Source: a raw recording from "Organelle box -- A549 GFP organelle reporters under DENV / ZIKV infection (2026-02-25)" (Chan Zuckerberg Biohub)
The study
Live A549 human lung adenocarcinoma cells, each well carrying one GFP-tagged organelle marker, were imaged in 3D every 6 h on a spinning-disk confocal, in two uninfected wells, one dengue-infected well and one Zika-infected well. Filming began a few hours after virus was added to the infected wells; no dose is given.

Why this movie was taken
It is one of 18 uninfected control fields for this marker (wells A2 and B2; this one is B2), for comparison with 9 dengue and 9 Zika fields. It was not picked for any event. Two grey panels show the same field. Left: GFP-tagged MAP1LC3B, a marker for autophagosomes, as a maximum projection that may not span the full cell depth (gamma 0.7, fixed contrast, brightest parts can saturate). Right: label-free phase, one plane. No nuclear or membrane channel is shown. Scale 0.352 µm per pixel. Only 4 frames, at 0, 6, 12 and 18 h after the first; cells can move, divide or detach unseen between frames. Bleaching, drift and focus are not corrected.

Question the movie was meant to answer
Without virus, how do the cells and the amount and distribution of the MAP1LC3B signal look over 18 h, and does anything change?

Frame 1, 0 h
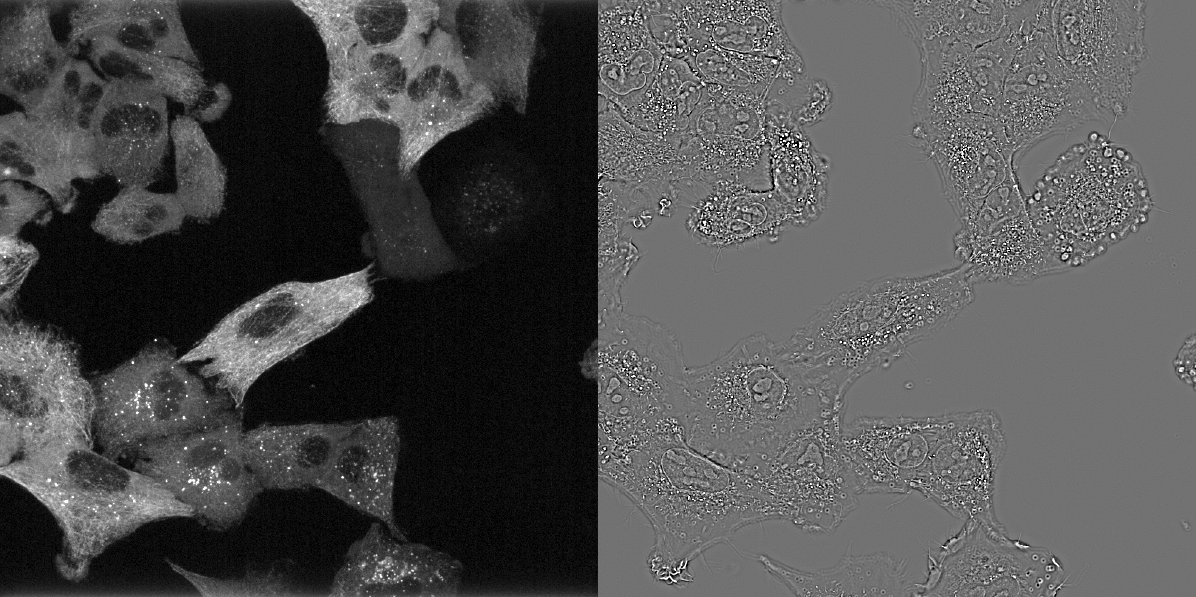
These A549 cells make GFP-tagged LC3B, which shuttles between two pools. Most is normally diffuse and unlipidated; when autophagy is under way, some is conjugated to phosphatidylethanolamine on growing autophagosomes and appears as puncta. Autophagosomes then carry their cargo along microtubules to lysosomes, where acid dims GFP and proteases degrade the LC3 inside. Puncta therefore report the balance between formation and clearance, not flux. This uninfected well shows how much that balance drifts by itself, the baseline for judging dengue and Zika.

At the start, basal autophagy appears uneven from cell to cell. Most cells hold LC3B mainly as cytoplasmic haze that is weaker over the nuclei, while neighbours in the lower group carry many puncta, some clustered beside the nucleus, probably where autophagosomes meet lysosomes. Aggregates of the tagged protein could look similar. In the bright elongated cell and some neighbours, LC3B lies along fine filaments, probably microtubules, which LC3 is known to bind, especially when abundant. Total signal also differs widely, probably through unequal expression.

The cells are mostly spread and adherent, in islands with open space to grow into. One rounded cell has a blebbed margin in phase and very little LC3B signal; it may be dying or detaching, but a single frame cannot settle that.

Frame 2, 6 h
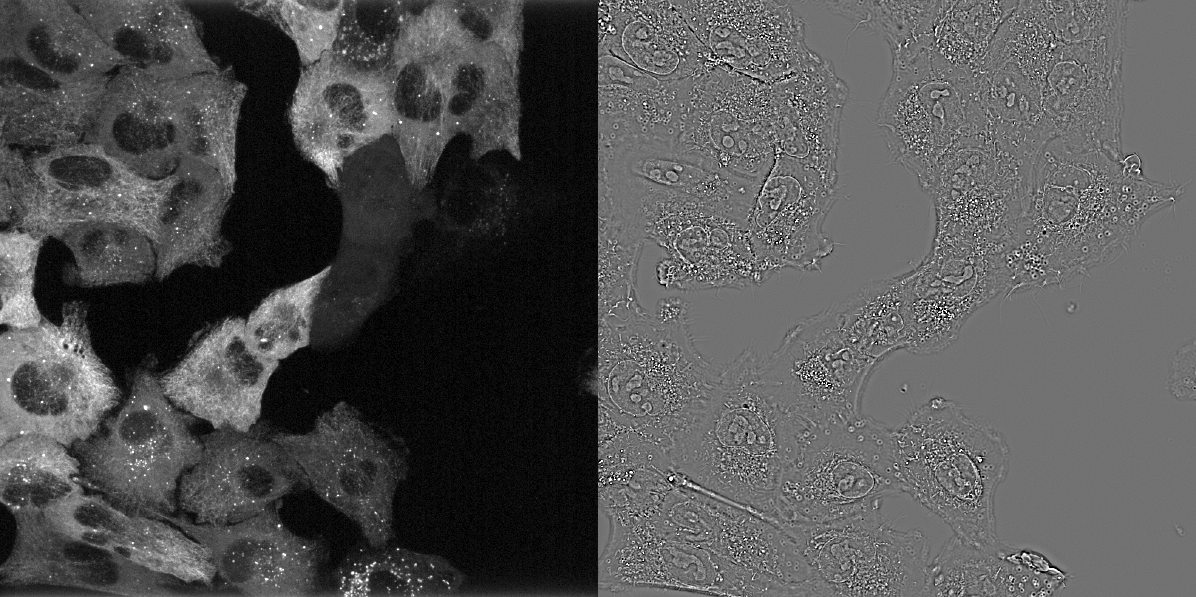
The uninfected cells keep spreading and probably dividing, without a field-wide shift in autophagy. Where the single elongated, strongly expressing cell lay, two smaller adjoining cells now sit with similarly bright LC3B. They are probably its daughters: each has nearly the mother's LC3B concentration and together they hold about 90% of its signal, as expected when division partitions a cytoplasmic pool. One is, however, almost twice as large as the other, mitosis fell between frames, and a neighbour moving in cannot be excluded. The filament pattern is less distinct in this pair, while filaments are now clear in a cell of the upper-left island, so microtubule-like labelling appears to vary with cell shape and expression.

Puncta remain uneven: several lower cells still hold many and the dim cells few. The lower group is nevertheless somewhat poorer than at the start, about 17 rather than 22 puncta per 1000 µm² of cell, while the whole field is unchanged at about 13. Autophagosome load can therefore ease locally as cells spread and turn over their puncta, though this does not measure flux.

The blebbed cell, earlier suspected of dying, is now apparently spread, with a visible nucleus and a pointed protrusion, so it was more likely attaching or respreading. The islands have also advanced into open space, narrowing the gap between them.

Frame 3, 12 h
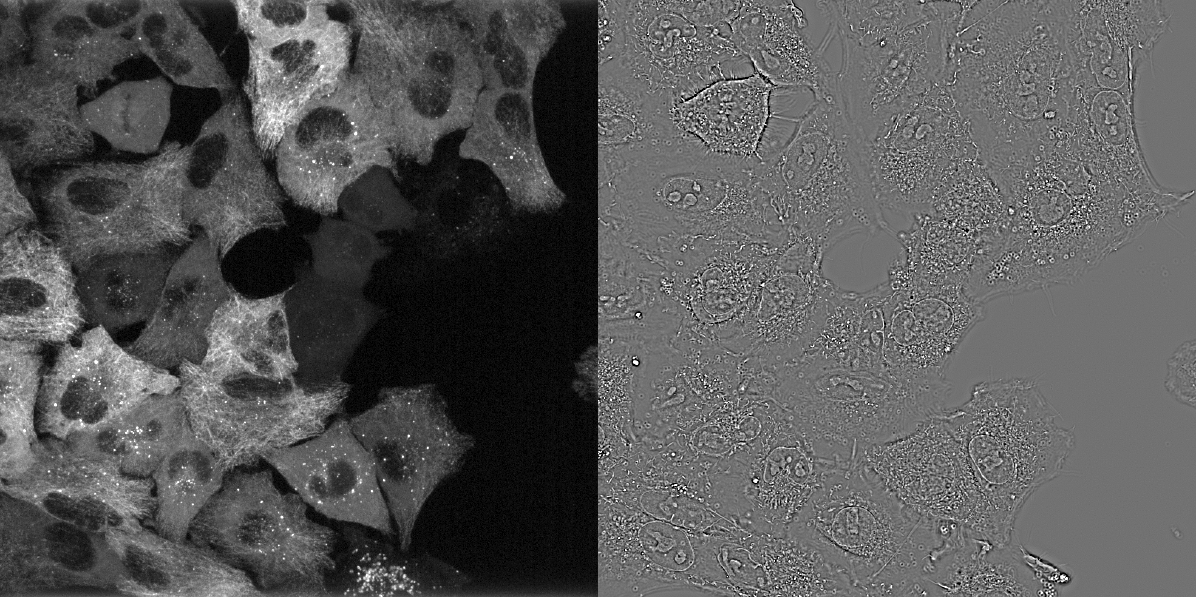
One cell of the upper-left island is caught in mitosis, the first direct evidence that these uninfected cells are dividing. It has pulled in from its neighbours, leaving thin retraction fibres in phase, and its nuclear void has given way to a narrow dark bar about 14 µm long, most likely a metaphase plate excluding LC3B. LC3B is slightly concentrated on both sides of the bar, roughly 10–25% above the surrounding cytoplasm, which fits weak binding to the spindle. Elsewhere it is diffuse, with only a few faint puncta and no filament network. As microtubules leave the interphase array and rebuild as a spindle, LC3B seems to follow, supporting the idea that the filaments are microtubules. Scarce puncta also fit the known repression of autophagosome synthesis in mitosis (PMC7138195), though LC3 alone cannot show it.

The weakly expressing cells have probably divided too. Two small cells now replace the upper one, each with about half its area and just under half its LC3B.

Filaments are now clear in several spread, bright cells, including the presumed daughter pair, where they had been indistinct; spreading probably restores a flat array, though focus may contribute.

The islands have met, their advancing cells enclosing a smooth, round gap about 30 µm wide whose edge may be under tension. Puncta remain cell-specific, with no field-wide rise, so growth and crowding have not visibly shifted basal autophagy.

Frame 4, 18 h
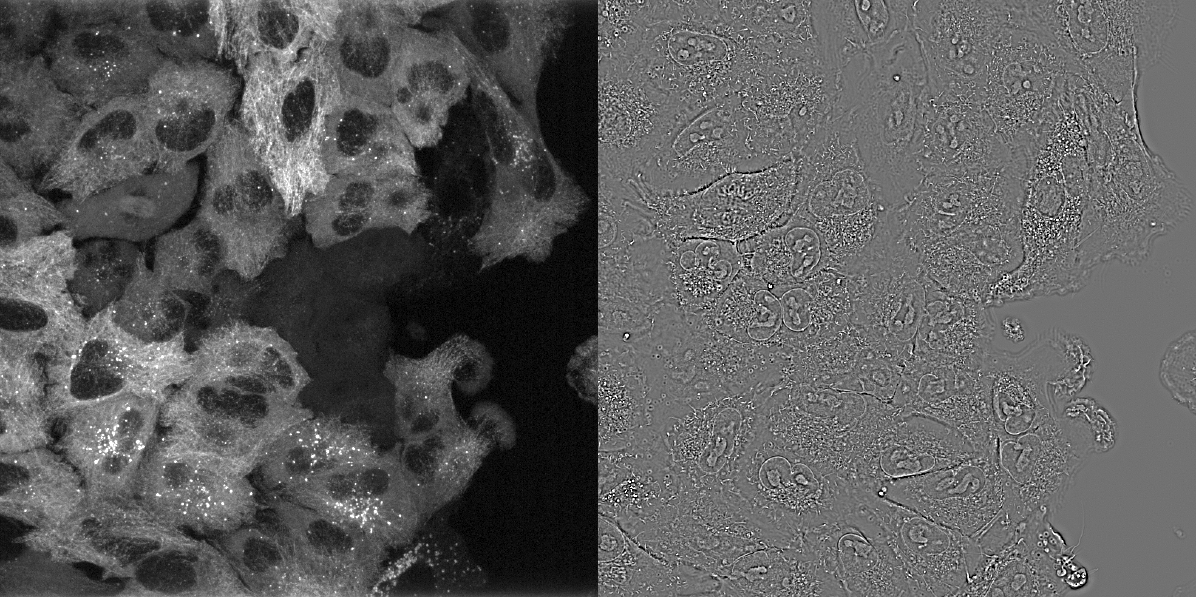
A cell of the upper-left island is now dividing, probably in anaphase: two dark chromosome masses about 8 µm apart flank an LC3B band brighter than the rest of its cytoplasm. This fits LC3B on spindle microtubules between the separating chromosomes, though a thicker cell centre could add to it. It is probably a second division, because metaphase normally lasts far less than 6 h, but the earlier metaphase cell may have moved and been delayed; their total LC3B is similar. That cell's daughters cannot be identified. Two interphase cells lie where it was, but one has the three-nucleolus nucleus of the filament-bearing neighbour, which has moved in, and together they hold about three times its LC3B.

The round gap has closed from both sides: weakly expressing cells cover about half of it and brighter upper-left cells most of the rest. At the free edge, two cells extend curled lobes, probably ruffling or partly lifting lamellae.

Several lower cells hold more and brighter puncta than at 12 h, clustered near their nuclei, while the dividing and weakly expressing cells hold few. Autophagosomes may be forming faster or clearing more slowly there, perhaps with crowding or nutrient depletion; aggregates and focus are alternatives. Yet the lower group, at about 20 puncta per 1000 µm² of cell, only returns toward its starting 22, and the field stays near 13. This is local fluctuation rather than a sustained rise, so a similar cluster under dengue or Zika would not by itself indicate infection.

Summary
A549 cells keep GFP-LC3B mostly in a diffuse cytoplasmic pool. Some is conjugated to the membranes of autophagosomes, which later fuse with lysosomes, so puncta reflect formation minus clearance. At 0 h the cells formed separated islands: several lower cells held clusters of puncta, others mainly haze or filaments, probably microtubules. By 6 h the islands were advancing and a bright pair had replaced one elongated cell, probably by division; the blebbed cell had apparently spread. At 12 h a cell probably in metaphase had drawn in and showed few puncta, no filament network and slight spindle-like LC3B enrichment, while a weakly expressing cell had probably divided. The islands had joined around a round gap. By 18 h weak and brighter cells had closed that gap from both sides, a cell was probably in anaphase, and several lower cells held bright perinuclear puncta. The population thus grew and spread while autophagosome load fluctuated cell by cell, plausibly through differences in expression, cell-cycle stage and local turnover.

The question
The movie answers it mostly as "no sustained change". Without virus, the cells stay healthy enough to spread, join and divide: the area covered by LC3B-expressing cells rises from about 51% to 85% of the field. Mean LC3B brightness within that area is steady to within about 4%, so total signal grows with cell cover, not with expression per area. Individual brightness stays very unequal and most signal remains diffuse or filamentous. Round puncta stay at 12–13 per 1000 µm² of cell throughout. The lower group goes from 22 to 17, 17 and 20, a fluctuation rather than a trend. In three other uninfected fields, density fell or stayed flat. One dengue and one Zika field rose about 1.6–1.7-fold, a hint only, since single fields are not replicates. Projection, saturation and four time points limit small differences, and none of this measures autophagic flux.

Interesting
1. The weakly expressing cells have only a shallow nuclear void: LC3B over the nucleus is about 65–95% of the cytoplasmic level, against 20–25% in brighter cells. They may hold more marker in the nucleus or contain cleaved GFP, which spreads evenly where tagged LC3 does not (PMC2843706). Autofluorescence is unlikely to dominate, because the blebbed neighbour is about two to five times dimmer and has a clear void. Confidence is moderate for the difference, low for its cause, since projection adds cytoplasm over the nucleus. Single-plane imaging with a nuclear stain, untagged controls and GFP blots would test this.

2. A cell at the lower edge, probably the same one throughout, keeps dense puncta while its haze falls to about half by 12 h. It may have unusually high LC3 lipidation, slow lysosomal clearance or stable aggregates. Persistence is moderately certain, the cause unknown. Bafilomycin, a tandem mCherry-GFP-LC3 reporter and a lipidation-defective G120A mutant would help separate these, with p62 staining because unlipidated LC3 can also join p62 aggregates (PMC6625982).

3. Filaments are strongest in bright, spread cells and absent from both mitotic cells, where LC3B instead concentrates slightly beside the metaphase plate and between the anaphase masses. LC3B therefore probably binds interphase and spindle microtubules, perhaps through overexpression. Confidence is moderate. Tubulin co-labelling, nocodazole and endogenous tagging would test it, and whether it biases puncta counts.

